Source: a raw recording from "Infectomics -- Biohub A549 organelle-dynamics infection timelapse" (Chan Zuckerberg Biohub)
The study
Live A549 human lung adenocarcinoma cells carrying fluorescent reporters are imaged in 3D over time on Mantis, a combined label-free and light-sheet microscope, in three conditions: uninfected, dengue virus (MOI 5) and Zika virus (MOI 5). With this marker, 81 fields were filmed per condition, one well each.

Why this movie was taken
It is one of many fields in a collection recording cell and organelle dynamics during infection; it was not chosen for what it shows and may be uneventful. This well received dengue virus at MOI 5; no channel reports which cells are infected. Left: fluorescence, green = CAAX-mScarlet (plasma membrane), magenta = H2B-IFP (nucleus). Right: label-free phase of the same field, one plane. There are 11 frames, 120 min apart, from 5 to 25 h after infection (taking the archive's 'hours post perturbation' as the first frame); 0.260 µm per pixel. Fluorescence is a projection that may not span the cells' whole depth, reduced in size, with gamma 0.7 and fixed contrast; the brightest parts can saturate. Bleaching, drift and focus were not corrected. Fields of one well can overlap, so they are not independent replicates.

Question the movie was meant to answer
What, if anything, changes in the membranes, nuclei and overall appearance of cells in the dengue well over these 20 h?

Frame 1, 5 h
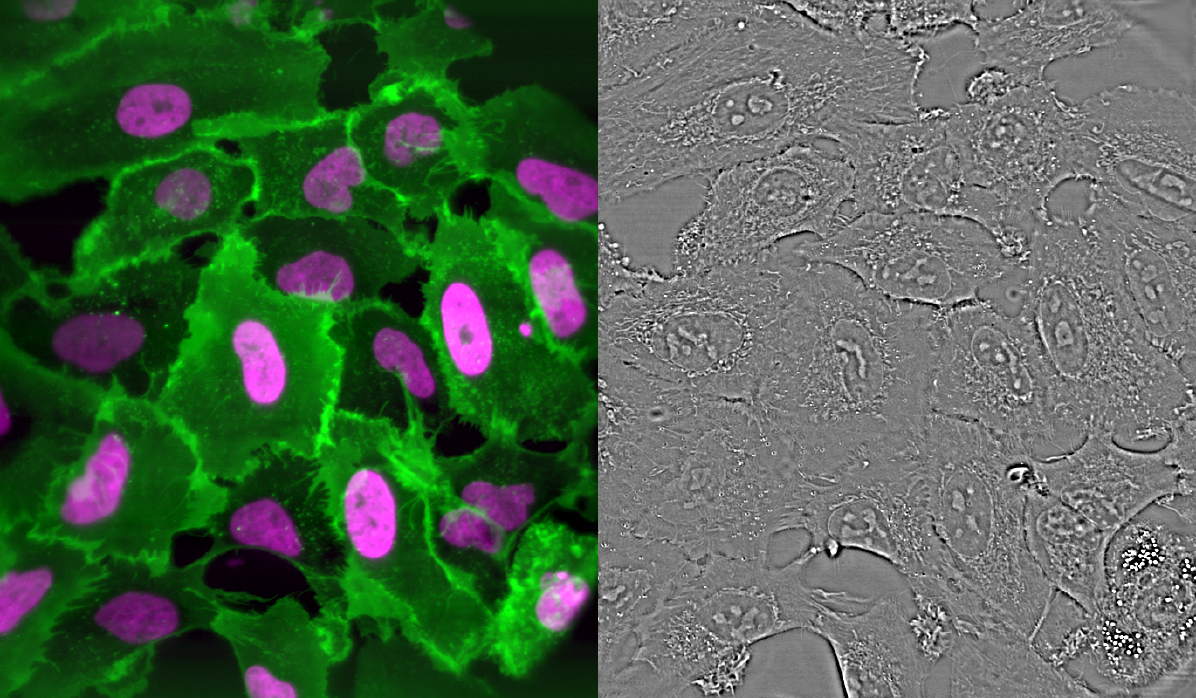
These A549 cells form a flat, not quite closed epithelial sheet. CAAX-mScarlet is anchored by its lipid tail to the inner face of the plasma membrane, so it reports cell edges, protrusions and overlaps, while H2B-IFP sits in chromatin and reports nuclear shape, division and death. Dengue virus is known to enter by endocytosis and copy its RNA on remodelled ER membranes in the cytoplasm. Neither marker labels that compartment, so infection can be read here only through indirect effects on shape, adhesion, division or survival.

At 5 h most cells look healthy and are in interphase. They are well spread, with short spiky protrusions and retraction fibres at their borders, and membrane crosses some nuclei where neighbours overlap. Their nuclei are smooth ovals or lobed, with nucleoli visible in phase and as H2B-poor holes; reporter level varies widely between cells, probably reflecting expression. No mitotic figure is evident. One cell, at the lower right edge of the sheet, is different: it is packed with highly refractile granules and has a small, lumpy nucleus, so it is probably stressed or dying. In other work, dengue progeny appear only many hours after entry, so this early state cannot be ascribed to the virus.

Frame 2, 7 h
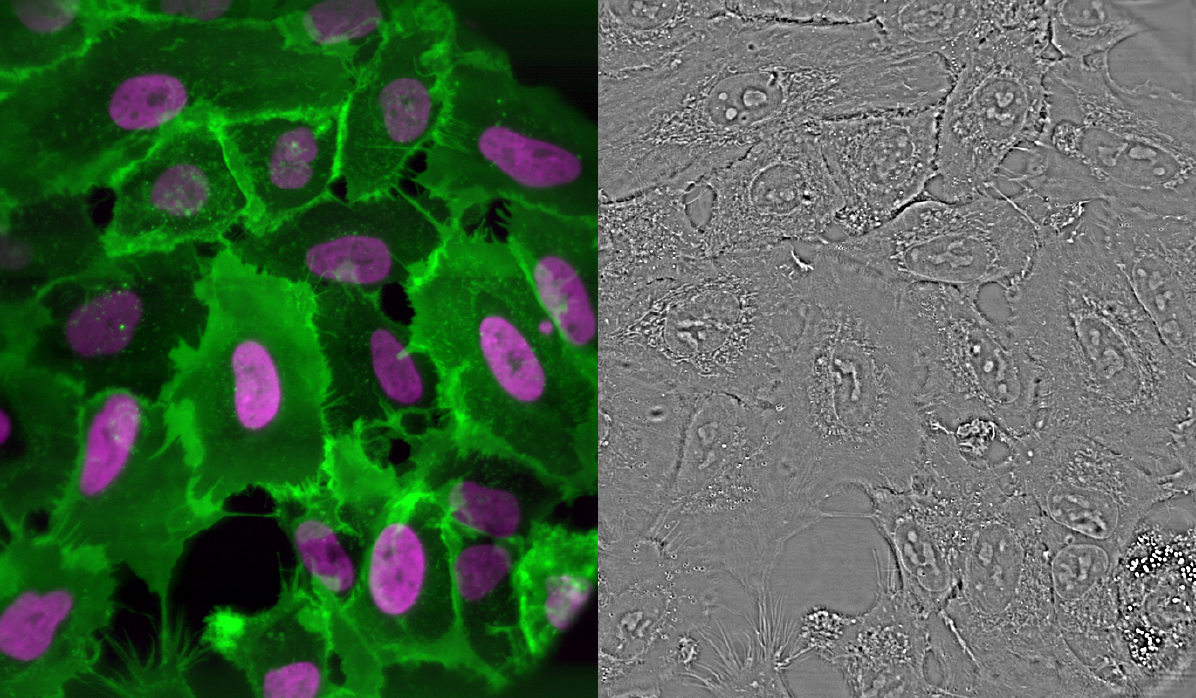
The cells are rearranging within the sheet by crawling. Some neighbours pull apart while others close ranks, and no cell visibly divides or breaks down. At the lower left, a cell beside a small gap has shifted toward its neighbours, and another has left its place below. The gap has widened, crossed by a thin membrane tether and fringed with long retraction fibres, the adhesive threads left when an edge withdraws faster than its adhesions release. Meanwhile, cells have spread over bare patches at the top and upper left, and two overlapping nuclei near the granular cell have separated. Actomyosin contraction and adhesion turnover probably drive this.

Motility like this is usual in subconfluent A549 cells, so it is not evidence of infection. Nuclei remain smooth with clear nucleoli; the dimming of the brightest H2B nuclei may be bleaching. The granular cell remains attached and packed with refractile granules, so if it is dying, it is doing so slowly.

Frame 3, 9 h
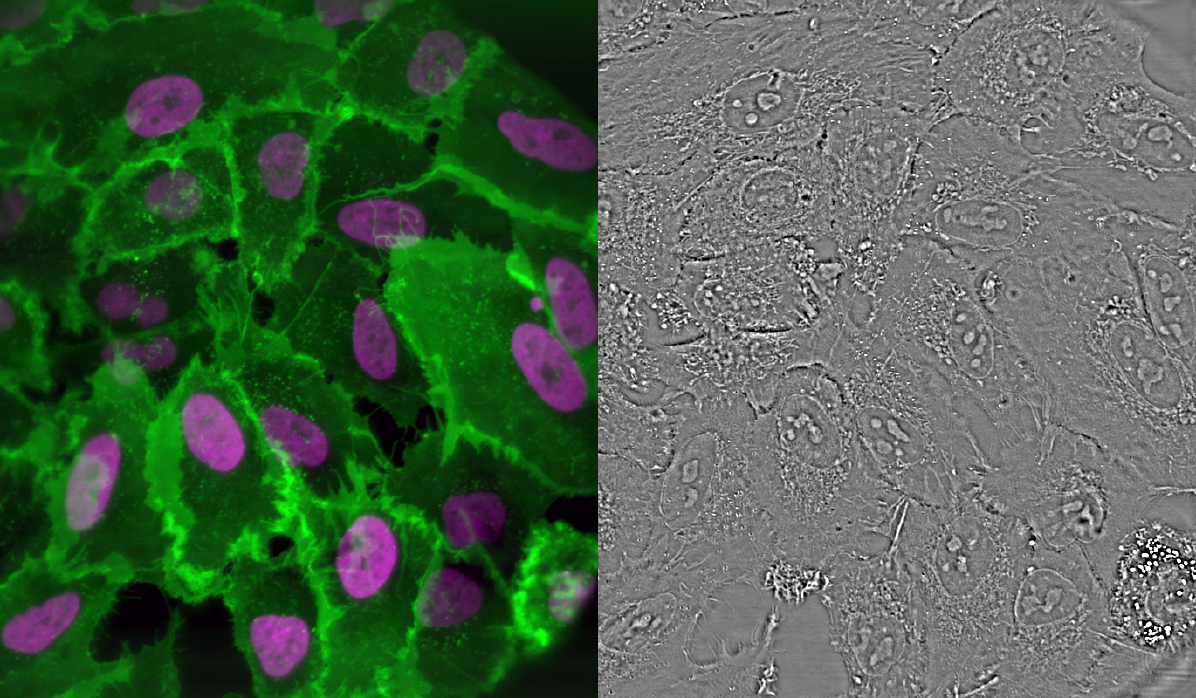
The sheet keeps reshuffling, and one cell has probably divided. At mid-left, a single dim oval nucleus at 7 h is replaced by two smaller nuclei lying side by side, each two-lobed, with a phase-dark boundary between them. Their combined H2B signal roughly equals that of the single nucleus, as expected if its chromatin was shared out. A549 mitosis usually takes about an hour, so rounding, separation and respreading could all fall between frames. The lobes may be chromatin not yet rounded up as the nuclear envelope reforms. Death by nuclear fragmentation is less likely, since the pieces are paired and not condensed. A neighbour crawling in is not excluded.

The bright central cell has crawled down into the large gap and borders it with ruffled membrane, so the bare area at lower left has fallen from about 760 to 330 µm². A neighbour's nucleus has apparently moved up alongside it, and a small ragged gap has opened farther right. Traction and adhesion release thus close one space while opening another. The granular cell persists, its membrane signal more concentrated at the rim but no brighter overall. None of this points specifically to dengue.

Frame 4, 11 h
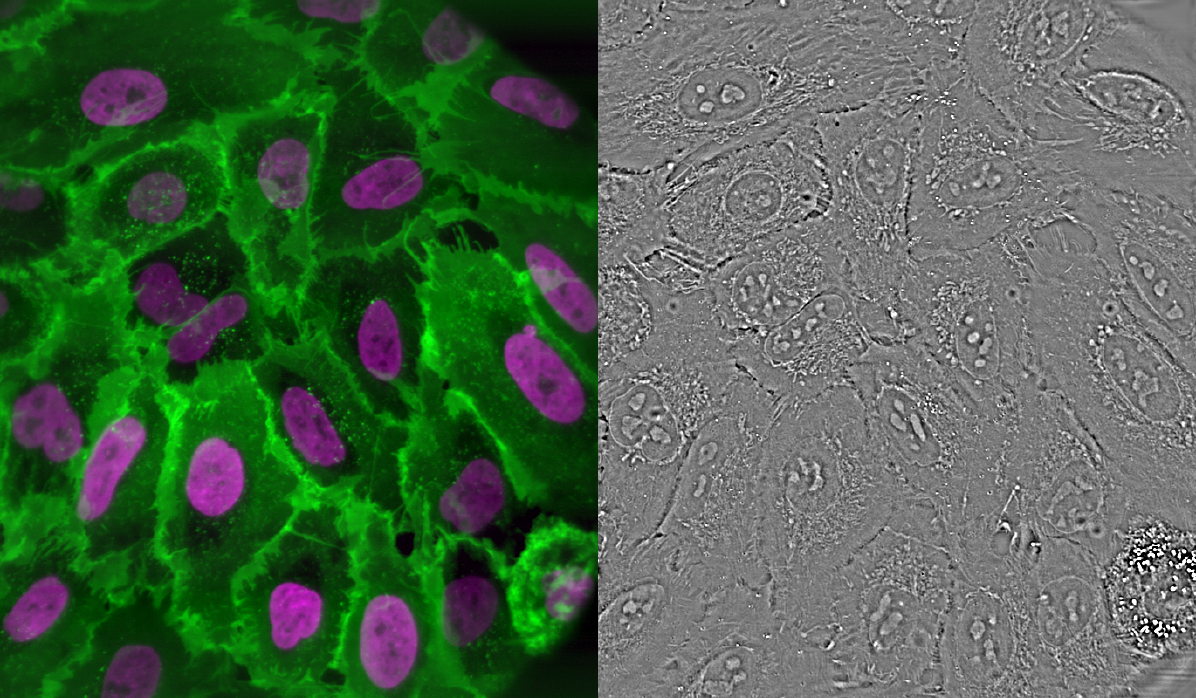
The sheet is closing up. Cells below the mid-left pair have crawled and spread until their edges meet, so the large lower-left gap and the ragged one farther right are almost gone. A nucleus has entered at the bottom, and several cells have moved down with their nuclei. Smaller openings remain beside the granular cell and below the upper-right cells, so adhesion is still turning over.

The paired mid-left nuclei now look larger and brighter, with distinct nucleoli and a membrane line between them. This strengthens the reading of a division: the daughters are probably respreading as their nuclei grow and nucleoli reassemble in G1. Their lasting two-lobed shape is more likely incomplete rounding or crowding than fragmentation.

At right, the small H2B body beside a large nucleus now abuts its edge. It is probably a micronucleus, common in cancer lines and also visible at 9 h.

CAAX puncta near nuclei are probably endosomes. The granular cell persists, and nothing here is specific to dengue.

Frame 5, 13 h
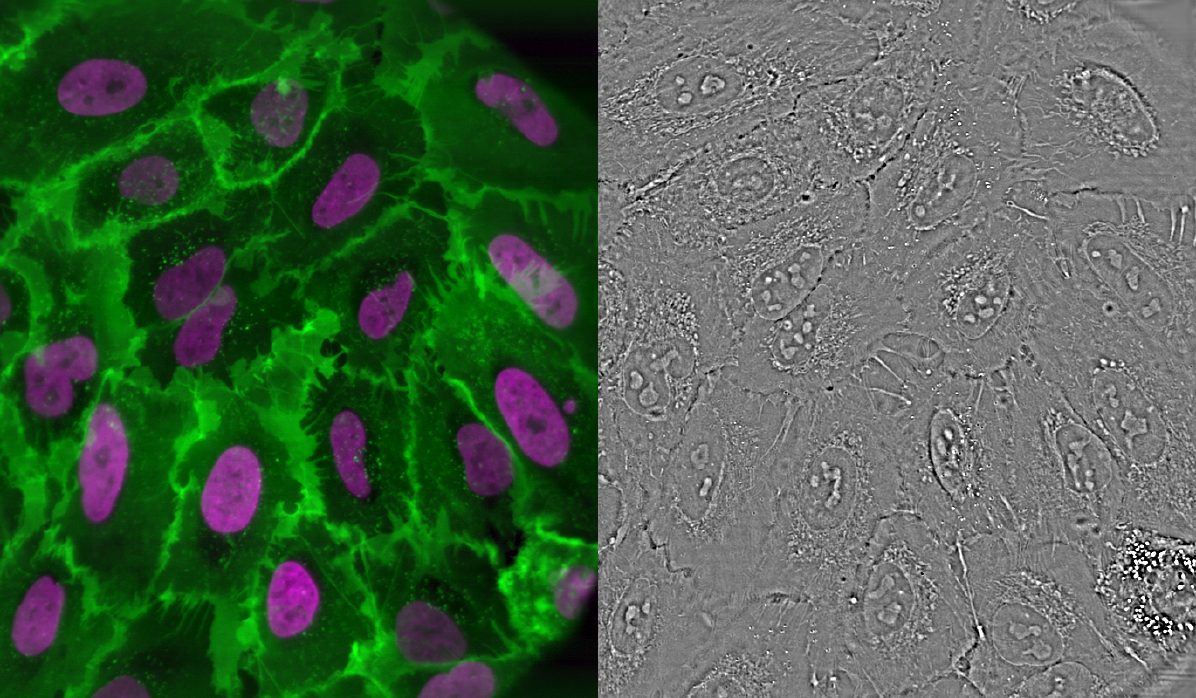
The sheet is now nearly continuous, but its cells keep crawling and trading contacts beneath that cover. Broad, ruffled CAAX-rich lamellae from the lower cells meet below the mid-left pair, where they probably overlap. The opening below the upper-right cells has closed, while small tether-crossed holes have appeared near the centre, so coverage is still being renegotiated.

The paired nuclei have become smoother and more oval, although the lower one keeps a waist, and a membrane line still separates them. This supports daughters settling into interphase and argues further against fragmentation.

Nuclei elsewhere are being moved and deformed: the far-left one is now deeply indented, and one right of centre is narrower and curved. Cytoskeletal pulling and crowding probably explain this, since nucleoli persist and chromatin is not condensed. The probable micronucleus now lies on the other side of its large nucleus, separated by a narrow gap, as expected for a separate body.

The granular cell remains attached. No clear mitosis, new death or dengue-specific change is visible.

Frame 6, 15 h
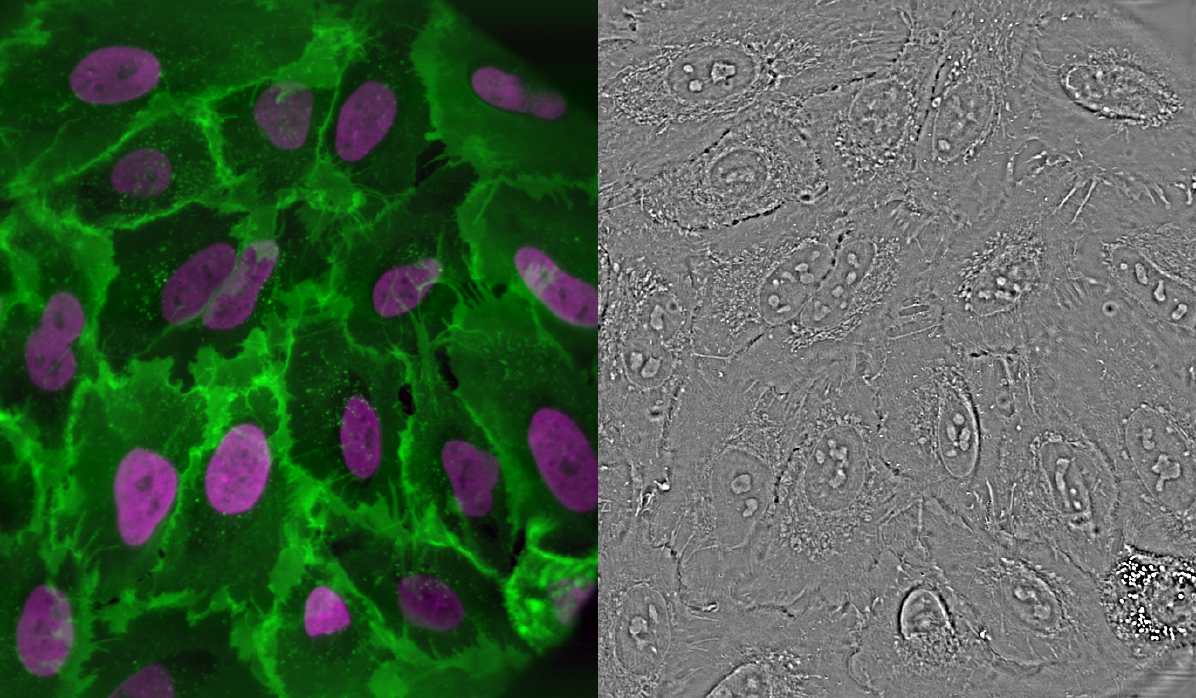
One cell near the bottom centre has changed more than its neighbours. Its nucleus has shrunk from a smooth oval of about 220 µm² to a blunt triangle of about 130 µm², and in phase it has a strong rim and granules gathered on one side. The cell has probably contracted and thickened, squeezing its nucleus. Its H2B has not brightened, as it should if the same chromatin were packed into a flat, smaller nucleus, so part of a taller nucleus may lie outside the captured depth. Early pyknosis or preparation for division is possible, but there are no fragments, blebs or condensed chromosomes, so its fate is open.

Elsewhere, crawling still reshapes the sheet. An upper cell has carried its nucleus up beside a neighbour's, while small gaps have opened near the centre and upper right, probably where contacts gave way under tension. The lower-left elongated nucleus is now broader and pear-shaped, and the far-left one is pinched like an hourglass, both keeping nucleoli, so these look like reversible deformations.

The probable daughters now lie side by side with membrane still between them. The granular cell persists. One compacted nucleus cannot be attributed to dengue.

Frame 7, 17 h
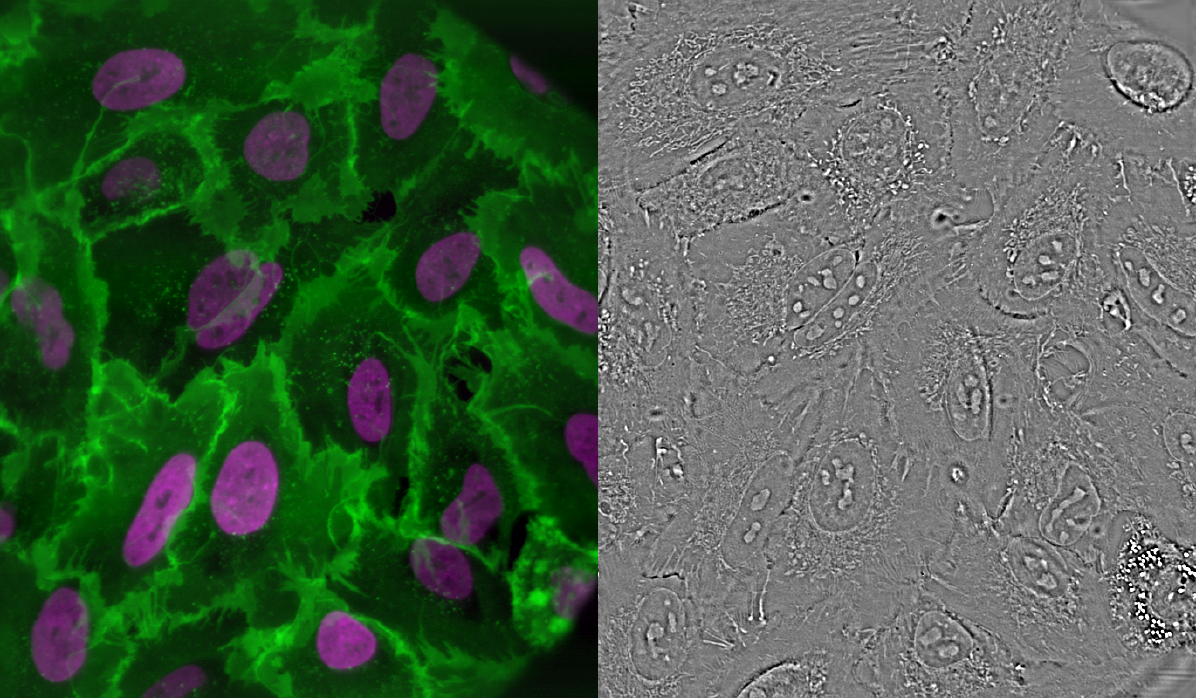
The compact bottom-centre nucleus has recovered. It is larger and rounder, at about 190 µm², with clear nucleoli, and its cell has lost the strong phase rim. This argues against early pyknosis or preparation for mitosis and supports the contraction-and-thickening reading at 15 h. Such a rim need not be brief or harmful: the upper-right cell has carried one since 11 h with its nucleus intact. That cell is now leaving the field, its outline rounder.

Elsewhere, the sheet keeps remodelling under tension. The lower-left nucleus has become a narrow ellipse along its neighbour's border, probably squeezed by crowding and actin cables, and two lower-right nuclei have drawn together. The probable daughters are pressed closer, still with membrane between them. Membrane loops surround a ragged central gap, and another gap has opened beside the granular cell, whose CAAX signal still includes bright clumps, possibly folded or internalised membrane.

An upper-centre cell has gained refractile granules around its nucleus. They could be lipid droplets or lysosomes, or a focus effect, and do not identify dengue infection.

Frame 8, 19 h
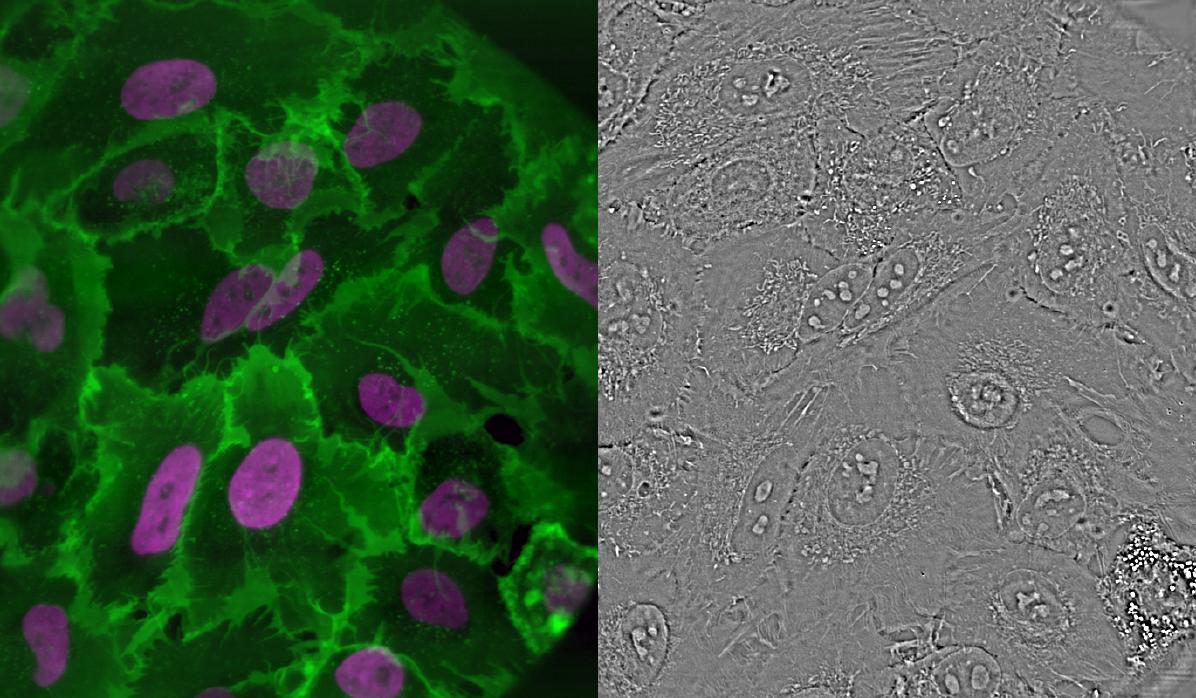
The sheet is still remodelling by traction, clearest in the cell right of centre. It has probably spread a broad lamella toward the ragged gap. Its nucleus has turned from an upright oval into a slightly smaller, tilted, notched one, with the strong phase rim it has shown to some degree since 13 h. Chromatin stays even, without fragments or condensed chromosomes, so reversible squeezing is likelier than pyknosis or mitosis. The gap's loops are gone, leaving what is probably the same opening as a smooth oval, as expected if tension or an actin cable now rounds its edge.

The lower-right nuclei have separated, with a membrane border between them, and the probable daughters have slid apart. The rimmed upper-right cell is no longer visible; it was already at the edge of the field and has probably crawled out of view, though detachment is not excluded. The granular cell is narrower and the gap beside it persists, suggesting slow retraction.

Granules persist in the upper-centre cell, making a momentary focus effect less likely. None of this is dengue-specific.

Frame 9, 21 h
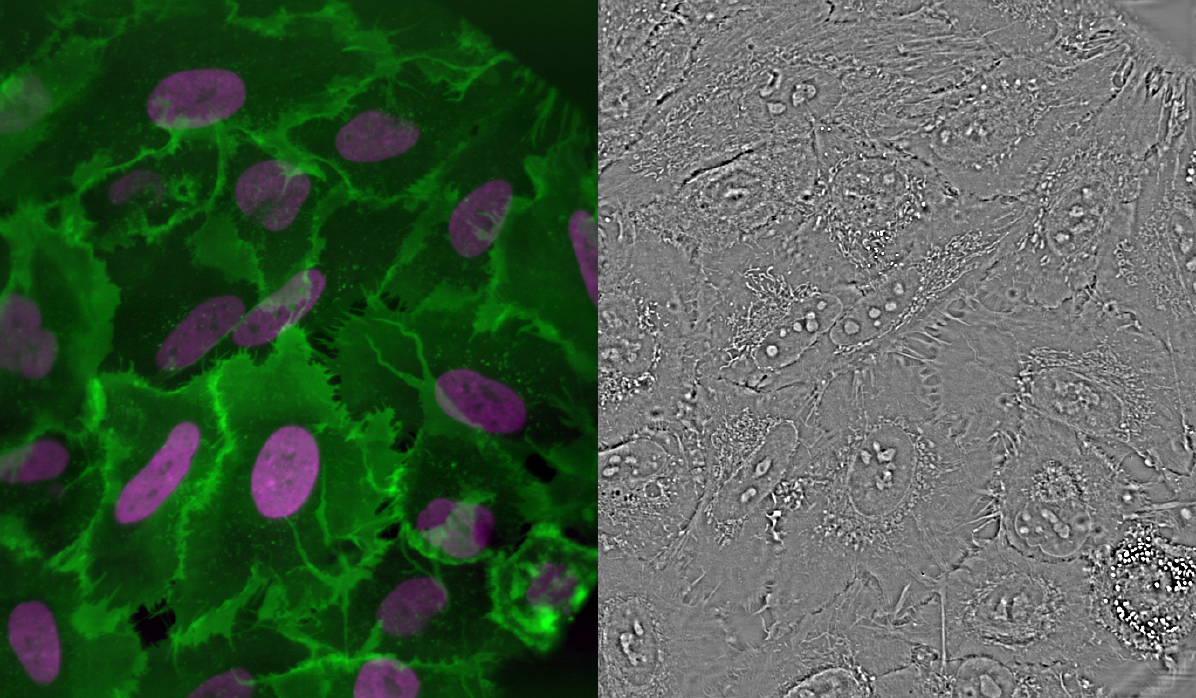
The squeezed cell right of centre has relaxed and crawled toward the right. Its nucleus has moved well over and is now a larger, smooth oval with no notch or strong phase rim, which supports reversible squeezing over pyknosis or mitosis. Behind it, its edge forms a comb of short spikes with bare slits between them, facing the central cell. These are probably retraction fibres and stretched contacts that still hold while its body pulls away. Its nucleus now lies close to where the smooth oval gap was; that gap has closed or shifted, while another has opened at lower left.

The probable daughters have slid almost end to end and stretched, and the lower-left nucleus has bent into a club shape, consistent with pulling and crowding. Refractile granules have appeared beside it, of unknown identity. The granular cell is rounder and more compact, suggesting continued contraction, but it remains attached. No new death or clear mitosis is visible, and nothing here is specific to dengue.

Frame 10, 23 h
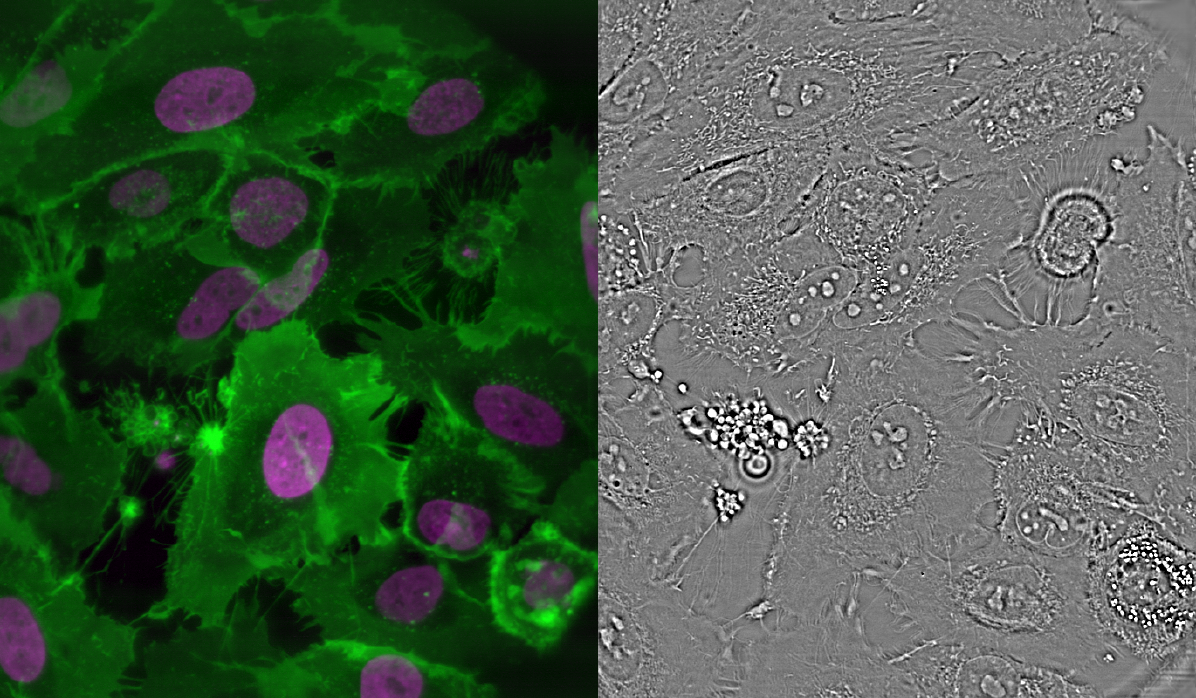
The cell with the bent, club-shaped nucleus at lower left has died, the first clear death in this field. Within two hours its flat body has become clusters of refractile, CAAX-lined blebs, and its large nucleus is gone, leaving only small H2B bodies among and beside them. This pattern fits apoptosis, in which caspases drive actomyosin blebbing and chromatin condensation and fragmentation. Membrane strands and bright CAAX knots still tether the remains to neighbours, which have not yet closed the gap. The granules beside that nucleus at 21 h may have been an early sign, so its bending was perhaps not only crowding.

The upper-right cell with the upright oval nucleus has apparently rounded up, with a thick phase rim and radiating retraction fibres. Mitotic rounding and early death both fit; its small, faint H2B spot cannot decide, since the projection may miss part of a tall cell.

Dengue can cause apoptosis in other work, but spontaneous death or light damage could explain this too. The granular cell remains attached.

